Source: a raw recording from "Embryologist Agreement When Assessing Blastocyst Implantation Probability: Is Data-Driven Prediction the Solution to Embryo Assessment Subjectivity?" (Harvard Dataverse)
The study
Embryologists and a data-driven model graded these videos for implantation probability, to compare assessments and examine subjectivity; three embryologists also gave morphology scores. There are no treatment or control groups. This embryo's grade and outcome are not given.

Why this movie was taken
It is one recording of many, not chosen for what it shows, and may be uneventful. It shows one living embryo in a round microwell of a time-lapse incubator (EmbryoScope-type, inferred). Grey is label-free transmitted light at one focal plane, with no fluorescent marker; the large bright ring is the well wall. There are 473 frames (about 469 distinct), about 15.0 min apart, from 0.8 to 118.7 h on the instrument clock; frame 100 = 25.5 h, 200 = 50.6 h, 300 = 75.4 h, 400 = 100.4 h. Clock zero is inferred to be insemination. Insemination method, culture conditions and pixel size are unknown. The 590 source frames were resampled to even steps, so an occasional frame repeats; the embryo-free end was cut. The compressed video was shrunk from 500 to 360 px, its labels blanked and one fixed linear contrast applied, without registration. Abrupt whole-field shifts in position, focus or brightness are probably from the instrument or dish handling.

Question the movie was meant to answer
How does this embryo's appearance change over the recorded culture period, and when, as material for judging its implantation probability?

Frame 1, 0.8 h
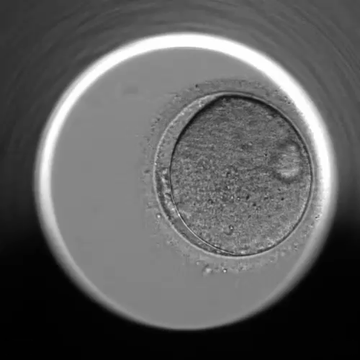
This is a human egg less than an hour after presumed insemination: a single large, undivided cell inside its glycoprotein coat, the zona pellucida, whose ragged outer surface still carries bits of debris, perhaps remnants of cumulus cells. The egg lies against one side of the zona, leaving a crescent of perivitelline space that contains granular material. Its cytoplasm is finely granular from organelles and stored maternal supplies, which provide the proteins and RNA for the first divisions.

In fertilised human eggs generally, the sperm triggers calcium oscillations that release cortical granules, harden the zona and complete meiosis II, expelling a second polar body. Two pronuclei then form, and the zygote cleaves at about a day. The embryonic genome takes over mainly around the 4- to 8-cell stage, before compaction and blastocyst formation by about day 5. The recording tests whether and when this embryo passes those steps, as evidence for its implantation potential.

No pronuclei or cleavage are evident, as expected this early, so fertilisation cannot be confirmed. A rounded pale patch near the egg's edge could be a polar body lying out of focus over the egg, a vacuole or a smooth endoplasmic reticulum cluster; its later behaviour should help decide.

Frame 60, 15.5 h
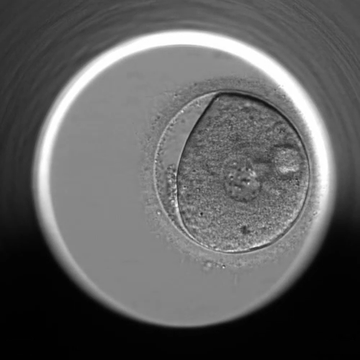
The egg has progressed to a pronuclear zygote, strong evidence that it was activated and probably fertilised. At 2.8 h a second pale patch appears beside the first, timing that suits meiosis II ending with extrusion of the second polar body, which other time-lapse work places at about 3.6-4.0 h (PMC11989818). Between about 5 and 10 h this second patch shifts inward and stretches while the first stays put. Amoeboid movement is common in second polar bodies (PMC11989818), so both patches are probably polar bodies lying over the egg, although a cytoplasmic structure is not excluded.

A round nuclear area emerges near the centre by about 9 h, close to the second patch, and remains at 15.5 h. The dark dots inside are probably nucleolar precursor bodies. Its compound outline at 15.5 h suggests two pronuclei overlapping in depth, but one focal plane cannot confirm the count. In human zygotes, microtubules and dynein bring the pronuclei together while their DNA replicates.

The perivitelline space widens gradually as the egg's free side flattens, probably through slight volume loss and cortical remodelling. No cleavage has occurred, as expected at this stage.

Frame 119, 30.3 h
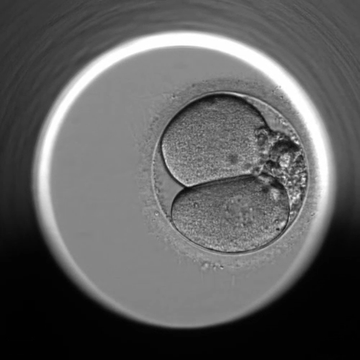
The zygote has completed its first mitosis, and by 30.3 h its two daughters are coming to the end of interphase. The pronuclear area is still present at about 18.8 h and gone by 19.0 h, so the envelopes broke down then, as happens when CDK1-cyclin B drives mitotic entry. A furrow cuts in at 20.8 h and two cells are separate by 21.0 h. That is several hours ahead of the means near 26-27 h reported for embryos that became blastocysts (PMC7365527), although the clock zero is inferred.

The daughters are similar in size. After cleavage they round and shift for about two hours, then settle into a broad, flat contact by 24.5 h, probably as cortical tension relaxes. A single round nucleus is visible in each cell by about 25.5 h and both are clear at 27.8 h, so each daughter has rebuilt one nucleus. By 30.3 h the upper nucleus has disappeared while the lower persists, suggesting that the upper cell enters mitosis first.

Fragments appear at the end of the furrow within half an hour of cleavage and persist, probably cytoplasm pinched off by an unstable cortex. They gather where the pale patches lay, outside the blastomeres, which favours the polar-body reading.

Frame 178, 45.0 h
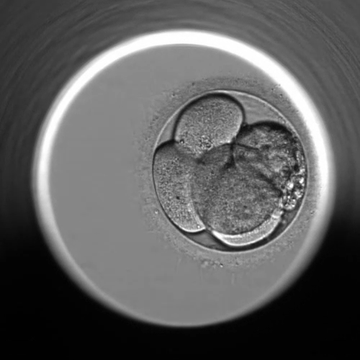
The embryo completes its second cleavage round and, by 45.0 h, begins the third. The upper blastomere divides at 31.5-31.8 h, following the earlier loss of its nucleus, and the lower one at about 32.3-32.5 h, leaving smaller, overlapping cells that most likely number four. A gap of under an hour suggests closely matched cell cycles. Cleavage partitions the egg's cytoplasm without growth, using largely maternal supplies.

The cells shift by about 33.5-35.3 h into a compact, probably tetrahedral packing that maximises contact within the zona, then hold it through 44.5 h. This calm is consistent with a long interphase, when DNA replicates, although nuclei are hard to resolve through overlapping cells.

The packing breaks abruptly between 44.5 and 44.8 h. The upper blastomere is replaced within one 15-minute step by a smaller rounded cell and a new cell-like profile beside the fragments, most likely its daughters. At least five cells are therefore present, though rearrangement alone cannot be fully excluded. The fragment cluster looks smaller, probably because the new neighbour displaces or covers it; resorption is possible but unproven.

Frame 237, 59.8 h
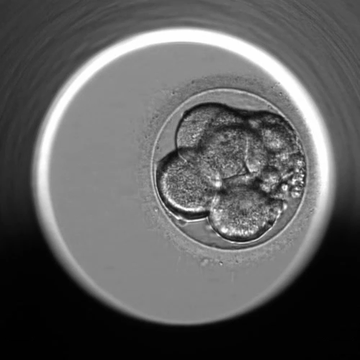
The embryo finishes most or all of its third cleavage round and then slows, reaching roughly eight cells on day 3. New, smaller overlapping blastomeres appear by 45.8-46.0 h, and another large cell splits by about 47.0-47.5 h. An abrupt change in the lower cells at 50.8 h could be a last division or one cell slipping over another. Overlap in one focal plane prevents an exact count. Divisions spread over some hours contrast with the near-synchronous second round, so the cell cycles have probably drifted apart.

From about 52 to 59.8 h the cells mainly rearrange. A gap opens between central blastomeres by about 52.5 h, is clear from 54 to 57.3 h and narrows by 59.8 h, while the upper cells draw away from the zona. This could be early adhesion, but the outlines remain rounded and separate, so compaction is not established. In human embryos generally, major genome activation occurs around this stage; these frames cannot show it.

The fragments persist, which argues against wholesale resorption. Additional small rounded profiles beside them late in the interval may be new fragments or ones newly exposed.

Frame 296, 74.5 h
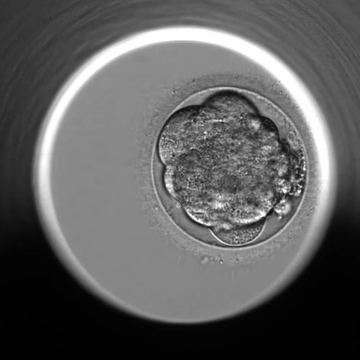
The embryo passes through a fourth cleavage round and then compacts into a morula. The rounded blastomeres change little until about 63.5 h, but smaller new profiles appear by 64.0 h and the last large blastomere on the free side has split by about 67 h, so there are now clearly more than eight cells. Their separate outlines weaken the idea of early adhesion at 59.8 h.

Compaction then takes hold in less than an hour: the cells are still distinct at 68.2 h, boundaries blur at 68.5 h, and by 69.0 h most are lost in one smooth-edged mass. In human embryos generally, actomyosin contractility raises tension at the outer cell surfaces while E-cadherin holds neighbours together, spreading their contacts. This prepares the outer cells for sealing and polarisation.

The morula does not stay smooth. Rounded cells bulge from its edge from about 72 h and are still there at 74.5 h, probably through mitotic rounding, incomplete incorporation or partial decompaction. The fragments remain outside, apparently excluded from the adhesive mass. No blastocoel is evident yet.

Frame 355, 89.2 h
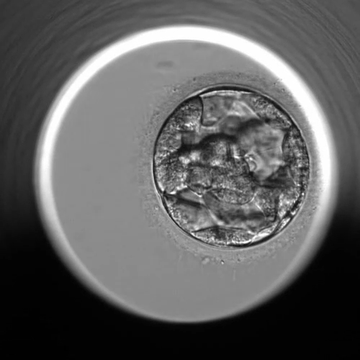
The embryo passes from morula to early blastocyst: its outer cells now seal and pump well enough to hold fluid inside. The morula first loosens, with cell outlines returning by 77.5-78.5 h and narrow gaps opening by 79.5-82.5 h, which supports partial decompaction or division rounding at 74.5 h. Those earlier gaps may not have been sealed lumens. The fast phase comes next: a distinct clear cavity is present by 84.5 h, and by 86.2 h broad cavities separate the cells and the embryo fills the zona, closing the perivitelline space.

In mammalian blastocysts generally, trophectoderm Na+/K+-ATPase drives ions inward, water follows, and tight junctions limit leakage. Mouse work shows that many small lumens can merge into one blastocoel. Here at least two spaces flank a central band of cells at 89.2 h, though they may connect out of focus. Some outer cells are stretching thin against the zona, as trophectoderm does; the band cannot yet be called inner cell mass. The fragments are squeezed against the zona and harder to see.

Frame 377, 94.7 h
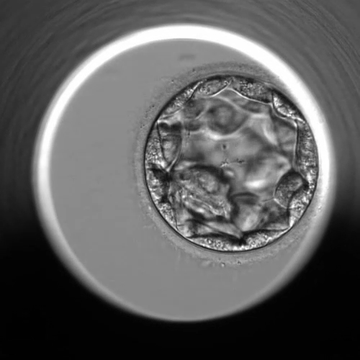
The embryo becomes an expanding blastocyst: its separate spaces merge into one dominant blastocoel, and fluid pressure now stretches the zona. Expansion first falters: at 90.2-91.0 h part of the outer layer pulls off the zona and a cell bulges into the gap, probably a brief leak or local contraction. Contact returns by 92.0 h, so the epithelium recovers quickly. Growth is fastest after 93.0 h; overall diameter rises about 11%, roughly 40% in volume if spherical, and the zona looks thinner.

The central band narrows and loses its visible bridge across the cavity by 93.7 h, perhaps because fluid pressure opens its weaker contacts. Its cells now form a clump against one side, the probable inner cell mass, although position alone does not establish fate. A rounded cell remains on the opposite wall.

Outer cells flatten into a trophectoderm-like layer. One rounds up at 93.7 h and is flatter by 94.7 h, possibly mitosis, but division is unproven.

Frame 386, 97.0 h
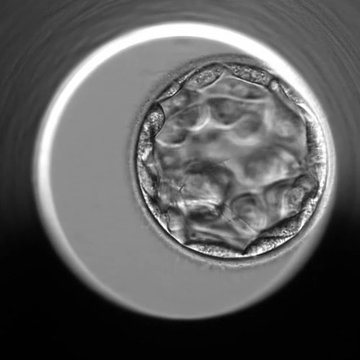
The blastocyst keeps expanding without a visible collapse, so its trophectoderm is now sealing and pumping steadily. Embryo diameter rises about another 10%, roughly a third in volume if spherical, and the zona thins markedly as fluid pressure stretches it. Many outer cells flatten further, thick mainly near their nuclei, while neighbours meet at ridges pointing into the cavity.

The clump on one side draws into a smoother, rounder mass by 95.2-95.7 h and keeps its position, strengthening the inner cell mass reading; its later blurring is probably defocus as the embryo enlarges. The rounded cell on the opposite wall spreads irregularly, rounds again at 95.7 h, and flattens by 96.2 h, so it probably belongs to the wall.

A fine beaded thread crosses the cavity until 96.5 h and then fades, while another runs from beside the clump to the wall at 96.5-97.0 h. These resemble the cytoplasmic strings that link inner cell mass to mural trophectoderm in other human blastocysts, where vesicle-like beads travel along them (PMC10366360). Cell edges or debris remain possible.

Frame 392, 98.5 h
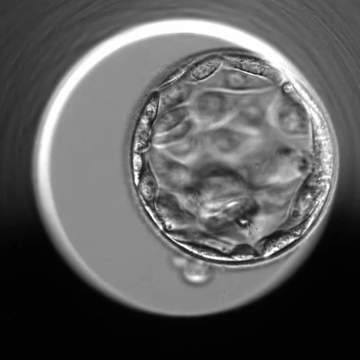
The blastocyst keeps expanding, and rounded material now sits just outside its zona. Embryo diameter rises roughly another 5-7%, the zona thins further, and the outer cells lie flatter with shallower ridges between them. Cells on the wall facing the viewer resolve as a polygonal sheet, several with a nucleus, as expected of a stretched, sealed trophectoderm.

A small rounded vesicle, absent at 97.0 h, is suddenly present beside the zona at 97.2 h, in the same step that brings different wall cells into focus, so it may have turned or floated into view. It stays nearby through 98.2 h, then is larger with a second lobe at 98.5 h. Fluid pressure could be pushing a trophectoderm bleb through a narrow gap, an early step of hatching, and the growth fits this. No gap is visible, and extruded fragments or debris remain as likely.

The probable inner cell mass loses its round outline after 97.0 h, mainly through the same change of focal level, and shows a domed edge again by 98.5 h. Threads beside it persist to 98.2 h, then only short ones remain near a refractile granule, perhaps retracted or broken strings.

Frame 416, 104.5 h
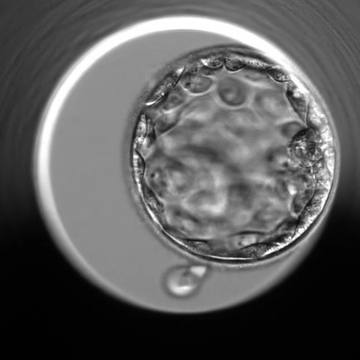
The blastocyst holds its expansion until 102.5 h, then contracts within half an hour and refills. At the low point, 103.0 h, the trophectoderm has pulled away from the zona on one side, its cells look thicker, and diameter is down by roughly a tenth (about a quarter of volume if spherical). The zona recoils and looks thicker, so the earlier thinning was largely elastic. Refilling is under way by 103.5 h and nearly complete by 104.5 h, so pumping and sealing recover within about an hour and a half. Actomyosin contraction or a transient junctional leak, perhaps as cells divide, could explain this. A small round body in the reopened space is probably one of the excluded fragments.

Trophectoderm cells become smaller and more scalloped. Rounded cells near the inner cell mass at 99.5-101.5 h suggest proliferation, but no division is resolved. A dark granular clump on the opposite wall is distinct from about 101.2 h and bulges inward during contraction. It lies on the side where the early fragments were pressed, so it may hold fragments or degenerating cells.

The probable inner cell mass stays in place as a domed, increasingly defocused mass throughout. The outside vesicle changes lobes and enlarges somewhat but does not retract during contraction, which weakens the idea of a freely connected hernia; a narrow-necked bleb or extruded cell remains possible.

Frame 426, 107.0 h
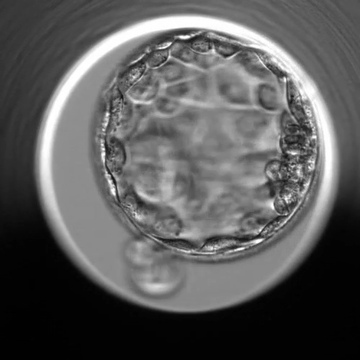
The blastocyst resumes net expansion after its brief contraction: its diameter rises roughly another 5% (about 15% in volume if spherical), with no new collapse visible. Trophectoderm sealing and pumping therefore remain effective. Cells facing the viewer form large polygons with straight, taut borders and visible nuclei by 107.0 h, consistent with a sheet under tension, though a change of focal level also helps reveal them.

The dark clump opposite the probable inner cell mass resolves by 106.2-106.5 h into a row of rounded, granular, cell-sized bodies, then lies flatter along the wall at 107.0 h with one still bulging as a sphere. This suggests a group of cells rather than a single mass of debris. They may be poorly integrated or degenerating cells. The probable inner cell mass still shows as a broad, defocused dome at its original site in the same frames, so the clump is a separate structure and less likely to be the inner cell mass.

The outside vesicle changes lobes, appears larger by 107.0 h, and moves with the embryo, supporting physical attachment. A bleb through the zona remains plausible, but no channel is visible.

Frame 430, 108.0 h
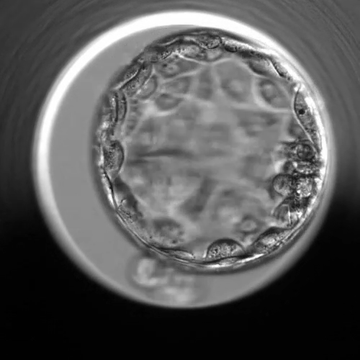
The blastocyst keeps expanding while one wall cell rounds up, so the trophectoderm apparently stays sealed as its cells change shape. Diameter rises roughly another 5-6% (about 15-20% in volume if spherical), with no collapse, as expected if ion pumping continues to draw in fluid.

On the wall nearest the outside vesicle, a trophectoderm cell that was long and flat at 107.2 h thickens by 107.5 h and is a dome by 108.0 h. Its shortened base and bulge into the cavity suggest mitotic rounding, when cortical actomyosin tension rises, but no chromosomes or daughters are visible. Local contraction or loosening from neighbours could look similar.

The clump on the side wall stays multicellular: one cell bulges as a clear sphere and keeps that shape through 108.0 h, while its neighbours shift. Weak adhesion is likely. The probable inner cell mass across the cavity remains only as a blurred mass.

The outside vesicle's large lobe loses its smooth outline after 107.2 h, perhaps by deflating or breaking up, though defocus could contribute.

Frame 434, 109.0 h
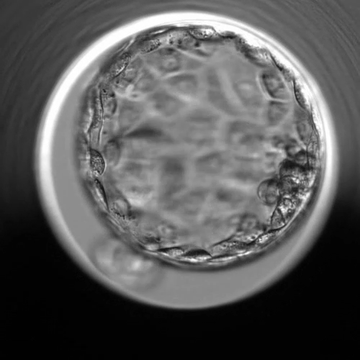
The blastocyst keeps filling, though more slowly, so trophectoderm sealing and pumping continue to outpace leakage: mean diameter rises by roughly 2% (about 6% in volume if spherical), without collapse. Cells facing the viewer keep a polygonal network of borders, several with nuclei, consistent with a stretched epithelium.

The domed cell on the lower wall is lower by 108.2 h and appears as a flat granular cell beside a dark, lens-shaped one by 108.5 h. That fits rounding followed by respreading, perhaps after mitosis, but the embryo turns and the optical section changes at 108.2 h, so daughters cannot be assigned.

In the side-wall clump, the spherical cell persists in the cavity while its neighbours stay attached. This supports a loosely adherent cell group. A dark curved edge at the probable inner cell mass's site, still visible through 109.0 h, suggests that the two remain separate.

The outside vesicle regains a rounded outline, so its earlier apparent deflation was probably defocus. It also shifts along the zona relative to wall cells, suggesting a flexible attachment, or none, rather than a fixed bleb.

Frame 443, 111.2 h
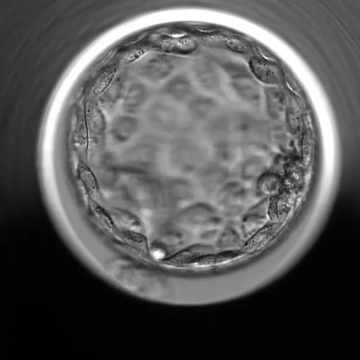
The blastocyst contracts mildly and refills, showing that its trophectoderm quickly regains net pumping. Diameter falls about 5-6% by 109.7-110.2 h (roughly 15% in volume if spherical). Wall cells thicken and scallop as tension eases, then the embryo nearly regains its size by about 110.7 h and fully by 111.2 h. A brief junctional leak or actomyosin contraction could cause this; the wall never visibly detaches from the zona.

At a junction on the lower wall, a small refractile body becomes distinct by 110.2 h and is a bright sphere by 111.2 h, with the neighbouring trophectoderm drawn into a steep fold beside it. It could be a vesicle, a lipid-rich body or a cell fragment. The outside vesicle lies just across the zona, so this might be a herniation site, but no channel is seen.

In the side-wall clump, the spherical cell persists, attached, without visible division. Its continuing roundness fits weak adhesion better than brief mitotic rounding. Across the cavity the probable inner cell mass shows as a rounded, blurred mass at 109.7-110.2 h, so the clump is more likely a second, loose group of cells than a displaced inner cell mass.

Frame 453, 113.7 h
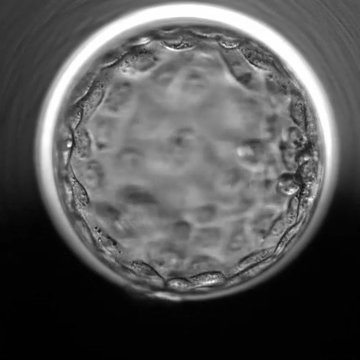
The blastocyst resumes steady expansion, so trophectoderm pumping continues to outpace leakage: mean diameter rises about 8% (roughly a quarter in volume if spherical), without collapse. It now nearly fills the microwell, and the outside vesicle flattens between the zona and the well wall without visible exchange with the embryo.

The refractile sphere at the lower junction flattens by 113.0-113.2 h, and a small lens-shaped, cell-like profile occupies its place by 113.7 h. It may be a small cell spreading as the fold opens, or a neighbour moving into focus. No passage through the zona is seen, which weakens the herniation reading.

A lower-wall trophectoderm cell near the clump domes at 111.7-112.0 h and the wall is flatter by 113.0 h, consistent with mitotic rounding. On the wall facing the viewer, two dark bodies appear side by side at 113.2 h, possibly daughters, but defocus prevents proof.

The side-wall clump spreads along the wall, its persistent spherical cell still attached, and a second, blurred refractile body is visible farther into the cavity by 113.7 h. A dark curved edge at the probable inner cell mass's site persists, so that mass probably remains, out of focus.

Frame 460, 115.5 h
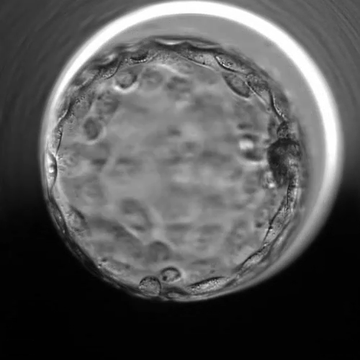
The blastocyst remains fully expanded while cells in its wall keep changing shape, and probably divide, so the trophectoderm still seals the cavity. The cavity shows little size change. The space that opens beside the embryo by 115.5 h mostly reflects displacement within the well, perhaps as the large embryo slips up its wall, not collapse.

The best division candidate so far lies above the side-wall clump. An elongated trophectoderm profile at 113.7 h becomes two bodies meeting at a border by 114.0 h and separating by 114.2 h. Both look flatter by 114.5-115.0 h, fitting cytokinesis and respreading, although chromosomes are not resolved. On the opposite side of the embryo, one dark oval cell at 115.0 h is replaced by two round dark bodies at 115.2 h, a weaker candidate because the embryo also shifts then. On the lower wall, another cell domes from 114.0 h into a sphere by 115.5 h, beside a second rounded profile; mitotic rounding or weakened adhesion could explain this.

The side-wall clump darkens and its cell outlines merge from 115.0 h, perhaps by tightening or by overlapping as the embryo tilts. The blurred edge of the probable inner cell mass fades at the same shift, and the outside vesicle is no longer clearly visible; the fate of both is unknown.

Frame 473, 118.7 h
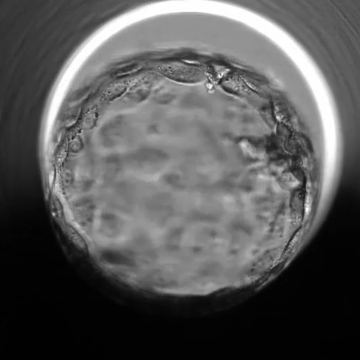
The blastocyst ends the recording fully expanded and still inside its zona. Its diameter hardly changes over three hours, so fluid entry and leakage are now roughly balanced, perhaps because the taut wall and zona resist further stretch. The trophectoderm remains a continuous, scalloped layer of granular cells, some with visible nuclei. The two rounded cells on the lower wall are gone by 116.0 h, but the embryo shifts at that moment, so neither division nor respreading can be claimed.

The side-wall clump looks looser again: its bright sphere is distinct at 116.0-116.5 h, and a second blurred body beside it stays visible to 118.7 h, when the clump's inner edge looks ragged. This weakens the tightening reading at 115.5 h and suggests poorly adhesive, possibly degenerating cells. Refractile clusters on the upper wall appear only at 118.2 and 118.7 h, amid focal shifts, so new cell death is unproven.

The embryo has therefore reached expanded blastocyst by day 5, with no hatching seen. No compact inner cell mass is in focus at the end, but the domed mass seen earlier lay out of the focal plane, so its absence here does not show that it was lost.

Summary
The embryo first divides the egg's cytoplasm into smaller cells, then builds an epithelium that pumps fluid. A nuclear area, probably two overlapping pronuclei, emerges by about 9 h and is gone by 19.0 h. Two cells are present by 21.0 h, each later showing one nucleus, and probably four by 32.5 h. Less synchronous divisions begin at 44.5-44.8 h and give roughly eight cells by 59.8 h, with fragments at one side. More cells appear from 64.0 h, and adhesion probably joins them into a compact morula in under an hour, by 69.0 h; it partly loosens from 72 h.

A clear cavity is present by 84.5 h, broad cavities by 86.2 h, and they merge into one blastocoel by 93.7 h. In mammalian blastocysts generally, trophectoderm ion transport draws in water while tight junctions hold it. Here the outer cells flatten and the zona thins as pressure rises. Brief contractions at 103.0 h and 109.7-110.2 h are followed by refilling. The final diameter is roughly 1.6 times the zona's original inner diameter, and expansion has nearly stopped by 115.5-118.7 h.

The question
The movie answers the question about appearance and timing clearly for the main stages, but only partly for quality. Pronuclear fading (19.0 h), first cleavage (21.0 h), cleavage stage with fragments (59.8 h), compaction (69.0 h), cavitation (84.5-86.2 h) and expanded blastocyst (98.5-118.7 h) give a complete sequence, reaching expansion before day 5. Published means for top-graded blastocysts are about 23 h for fading, 27 h for two cells, 38 h for four and 104 h for the start of blastulation (PMC7365527), so this embryo runs early. An offset clock could explain the 4-6 h lead at cleavage but not the much larger lead at cavitation. Speed, the continuous trophectoderm and repeated refilling are favourable. Fragmentation and a loose cell clump are cautions. Exact cell counts, pronuclear number and inner-cell-mass grade remain uncertain in one focal plane. Without ploidy, grade or outcome, implantation probability itself cannot be determined.

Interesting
The inner cell mass is probably present but out of focus. A smooth clump at 95.2-95.7 h persists as a domed, blurring mass to about 108 h, with a dark edge at its site to 114.7 h. A loose side-wall group with a long-lived spherical cell is visible opposite it at the same time, so it is more likely poorly integrated or dying cells, perhaps with excluded fragments. Confidence is moderate that the two are separate, low in the clump's identity. Focal stacks, then NANOG, GATA6, CDX2 and cleaved-caspase staining of research embryos would test this.

The blastocyst loses roughly a quarter of its volume between 102.5 and 103.0 h and mostly refills by 104.5 h. Junctional leakage during mitosis or actomyosin contraction could cause this. Confidence is high in the event, low in the cause. Impermeant dye entry, live actin or chromosome imaging, and myosin inhibition would separate these.

A vesicle outside the zona appears suddenly at 97.2 h, as the focal level changes, then grows and changes lobes to 109.0 h, yet does not retract during contraction. It may be a pinched-off bleb or an extruded fragment; confidence is low. Three-dimensional membrane imaging could reveal a channel, and photobleaching a cytoplasmic dye could test continuity.

